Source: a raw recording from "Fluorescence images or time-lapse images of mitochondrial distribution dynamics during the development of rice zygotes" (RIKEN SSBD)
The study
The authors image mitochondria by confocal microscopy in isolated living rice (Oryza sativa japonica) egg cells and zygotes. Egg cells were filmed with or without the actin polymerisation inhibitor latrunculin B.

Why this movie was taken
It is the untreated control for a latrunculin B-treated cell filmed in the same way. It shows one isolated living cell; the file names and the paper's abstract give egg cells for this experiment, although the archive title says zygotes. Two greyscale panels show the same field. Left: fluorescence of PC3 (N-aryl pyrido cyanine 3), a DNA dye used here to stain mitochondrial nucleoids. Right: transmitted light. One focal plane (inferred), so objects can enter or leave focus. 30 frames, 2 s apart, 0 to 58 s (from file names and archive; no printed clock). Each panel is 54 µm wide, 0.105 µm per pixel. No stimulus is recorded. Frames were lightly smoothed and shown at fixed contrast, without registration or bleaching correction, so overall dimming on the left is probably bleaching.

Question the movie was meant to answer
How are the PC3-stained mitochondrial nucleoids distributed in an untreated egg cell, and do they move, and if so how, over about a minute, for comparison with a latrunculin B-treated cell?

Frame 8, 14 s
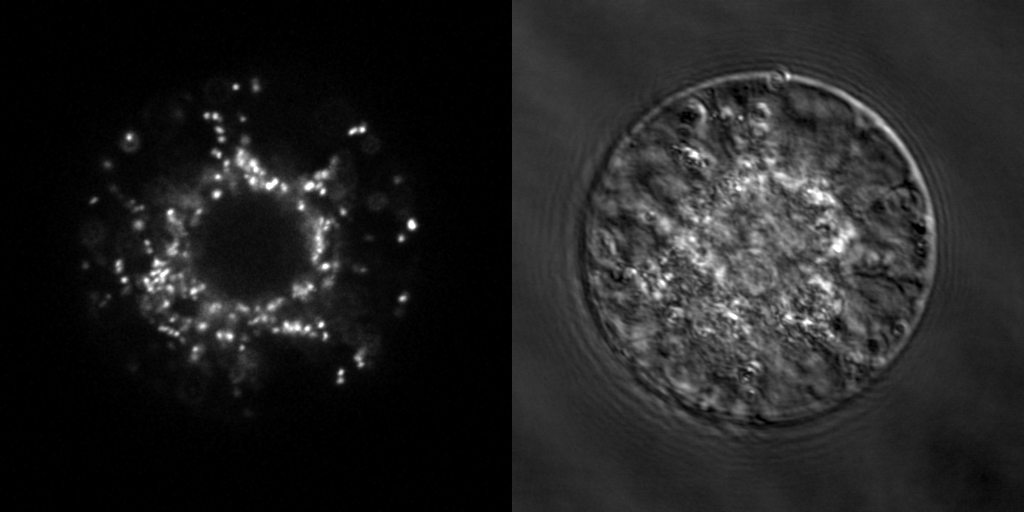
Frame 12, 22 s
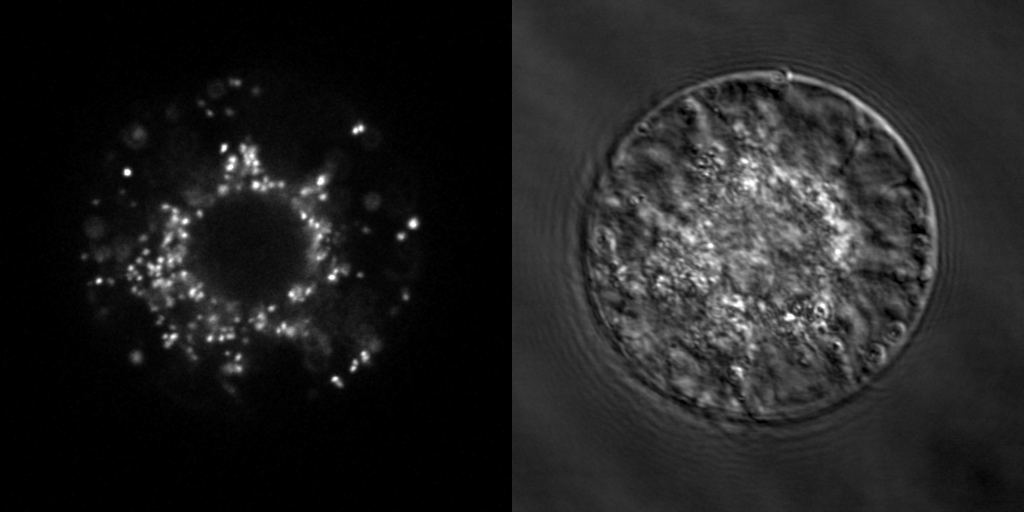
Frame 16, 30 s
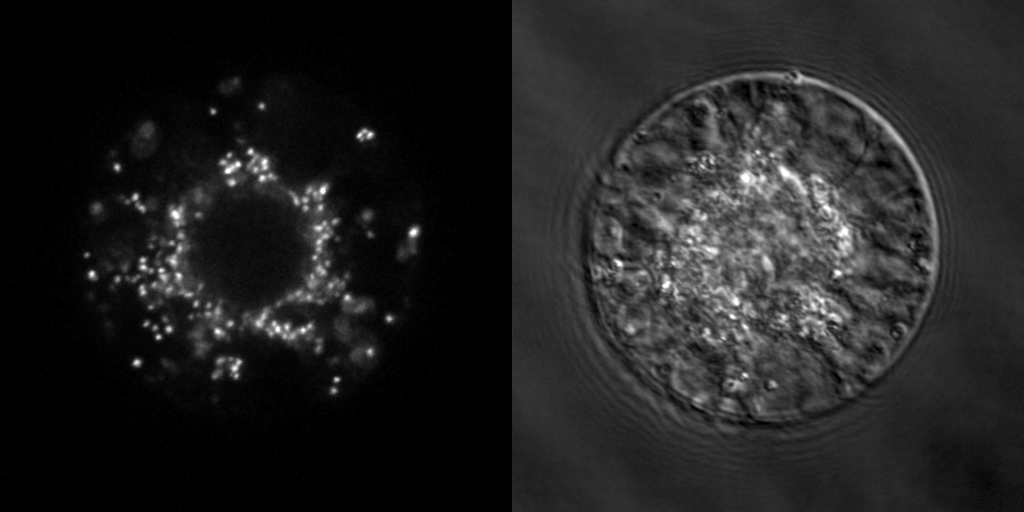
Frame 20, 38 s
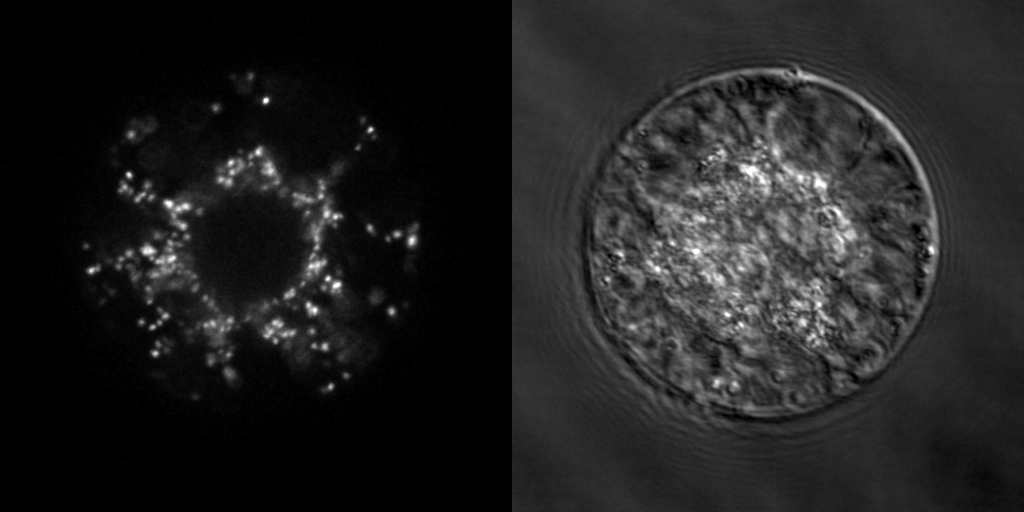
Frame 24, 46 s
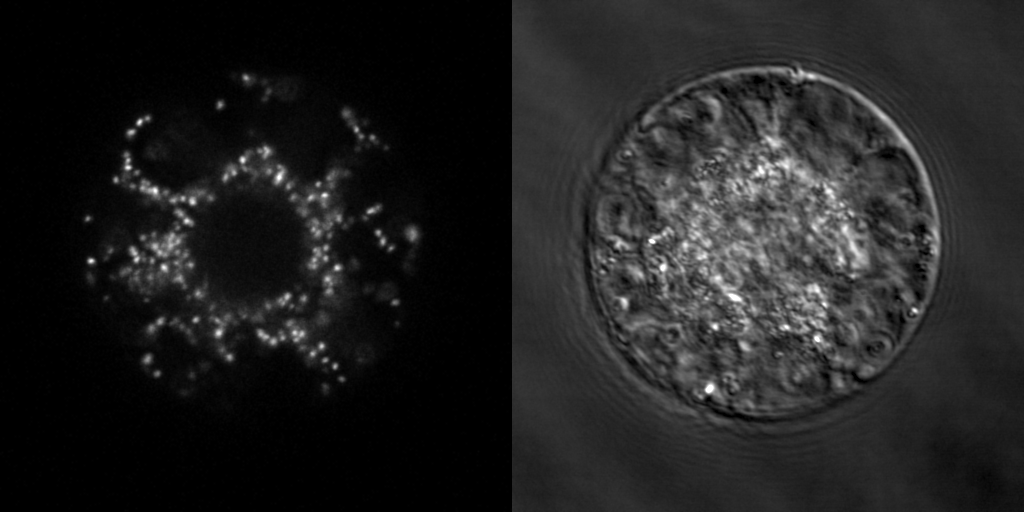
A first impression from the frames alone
Mitochondrial routes come and go, but the bases they leave from stay in place. The notes stress that routes dissolve within seconds. The contact sheets add that their bases last much longer. The tuft that feeds the outward file at 12-16 s stays at nearly the same position on the ring as a tuft (18-28 s), two clusters (30-36 s), an arch (38-52 s) and finally the spoke at 56-58 s. By 20-28 s the ring looks like a scalloped star with several corners. Nucleoid files may therefore be filled intermittently from stable exit sites. Such sites could be the roots of cytoplasmic strands, places where actin bundles meet the nuclear surface, or simply cytoplasm left in corners between vacuoles. The persistence is seen; the exit-site role is inferred.

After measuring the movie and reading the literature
Corners of a mitochondrial ring outlast its files
In one living rice egg cell, the ring of mitochondrial DNA spots around the nucleus keeps an outward tuft in about the same place for a minute while the spots in it rearrange within seconds, but one minute is too short to show that such corners are fixed rather than slowly changing.

The decisive tests come first. The movie cannot show that the bases of nucleoid routes stay fixed. Compared with surrogates that rearrange at random at the measured rate, persistence where files leave the ring is ordinary for three of four choices of centre (p 0.19-0.33). Farther out it is exceptional, but loses significance without the dense flank (p=0.12). Tonoplast, actin and replicate-cell tests cannot be run: there is one untreated cell.

What is seen in that cell is simpler. PC3-stained nucleoids ring the nucleus, with corners pointing to the cortex. Of seven peaks in the angular profile, three (the top tuft, one at about 50 degrees and the dense flank) are present in all 30 frames, while two are no commoner than chance. These were picked from the same data and depend on smoothing; with heavier smoothing one sector is always present, as expected by chance. Corners picked early reappear late at all three thresholds once a small cell rotation is corrected, but at only one of three without that correction. Inside the tuft the fine texture is mostly lost in 10 s and gone by 40 s, so the outline outlasts its contents.

The likeliest reading, about 65%, is geometry: granular cytoplasm in wedges between smooth domes that exclude nucleoids. Transmitted-light texture matches nucleoid density by angle in three of three time blocks, and at 11-14 um still does without the flank. It fails without the flank at 8.5-11 um, and closer to the ring. That the domes are vacuoles is inferred. Slow random rearrangement is the main rival.

The exit-site role is not supported. Depending on threshold, 4-8 of 6-12 nucleoid appearances farther out followed an above-average base, never significantly more than at other angles (0 of 10 settings). The early file ran along the tuft's left flank, whereas the last spoke rose from its apex. The test is weak.

Could processing have made this? Drift, bleaching and four centring choices were checked. Time-averaging does make corners look steadier than single frames, and one optical plane misses out-of-plane strands.

The latrunculin B cell has no such ring; its coarse pattern persists more, so it neither supports nor refutes a role for actin.

The nearest paper opened, PMC1190192, shows strands radiating from the nuclear region of tobacco cells with chloroplasts along them. What remains is a small description in one rice egg cell. The source paper was not found; the record does not mention corners.

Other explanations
1. Slow random rearrangement: corners are dense patches that drift apart over more than a minute, with no fixed structure (about 22%). FOR: surrogate tests at the base shell (p 0.19-0.33 for three centres) and all shells tested without the flank (p 0.10-0.56). AGAINST: all-angle result at 11-14 um, rotation-corrected split test (35), and the match to transmitted-light texture (14, 27, 36). The movie is too short to decide.
2. Specialised exit sites that intermittently fill files (about 7%). FOR: events near the tuft and the 50 deg corner; base above the mean before 4-8 of 6-12 events, depending on threshold (35). AGAINST: in 0 of 10 settings was the prior base significantly enriched (p=0.061-0.20; at the main setting 6 of 9 events, 5 of 9 rotation-corrected, p=0.18) (35); inner and outer density covary near zero lag (r about 0.2) without clear inner-first order (14). Weak power, not excluded.
3. Actin anchored on the nuclear surface (about 4%). FOR: actin converges on the rice egg nucleus (PMC6491811); the treated cell lacks the ring (5). AGAINST: no stable angles at 5.5-7 um (12), though a filled ring could hide anchors; the treated cell has a persistent coarse pattern (16). One cell per condition; actin not imaged.
4. Drift, bleaching or display artefact (about 2%). AGAINST: drift corrected, per-frame normalisation, four centring choices give similar early-late correlation (0.55-0.76 and 0.81-0.87) (35).

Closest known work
Nearest: PMC1190192 (opened, passages). Tobacco suspension cells: transvacuolar cytoplasmic strands radiate from the nuclear region to the periphery and chloroplasts parallel them. Same: organelles round the nucleus and along strands between vacuole lumina. Differs: cell type, organelle, no time course of strand bases. Left as new: only a description, in one rice egg cell, of corners of the nucleoid ring that outlast the fine arrangement of their spots.
PMC4411111 (opened, passages): transvacuolar strands as transient, mobile, formed by actomyosin; Arabidopsis seedlings, no mitochondrial ring.
PMC2504477 (opened, passages): nucleus-oriented strands with actin cables carry the most vigorous organelle movement; epidermal cells.
PMC10095797 (opened, passages): Arabidopsis egg and zygote; mitochondria kept out of a region probably occupied by vacuoles, associated with F-actin in zygotes, latrunculin B breaks up mitochondrial filaments. No ring corners.
PMC6491811 (opened, passages) and PMC7317025 (opened, passages): reviews of actin meshwork converging on, or moving inward in, rice egg cells or zygotes; no mitochondrial corners in passages read.
PMC8113587 (opened; no match for rice, egg cell or zygote): the dye paper. PMC4119036: not in open collection. PMC4221737: search result only, not opened.

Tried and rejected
Went against the reading: base-shell persistence vs gradual-rearrangement surrogates (p 0.19-0.33 for three of four centres); every shell without the dense flank (p 0.10-0.56) and always-on sectors (1 observed, P=0.85, 0.80) (36); split test without rotation correction at two of three thresholds (p 0.14, 0.18) (35); file-onset test, 0 of 10 settings significant (35); nuclear-surface shell and two other shells (12); texture at 7-8.5 um and brightness at 8.5-11 um (14); texture at 8.5-11 um without flank (p 0.11) (36).
Dropped: per-frame nucleus fit as centre, jittery (8, 12); rim-texture correlation for rotation, too weak (r 0.2-0.4), so a rim marker (4-5 deg clockwise) and profile alignment (2-8 deg) were used (20). The rotation correction was chosen after seeing the data. Not run: tracking single nucleoids from ring to file (2 s too coarse); tonoplast, actin, and replicate-cell tests (no data).

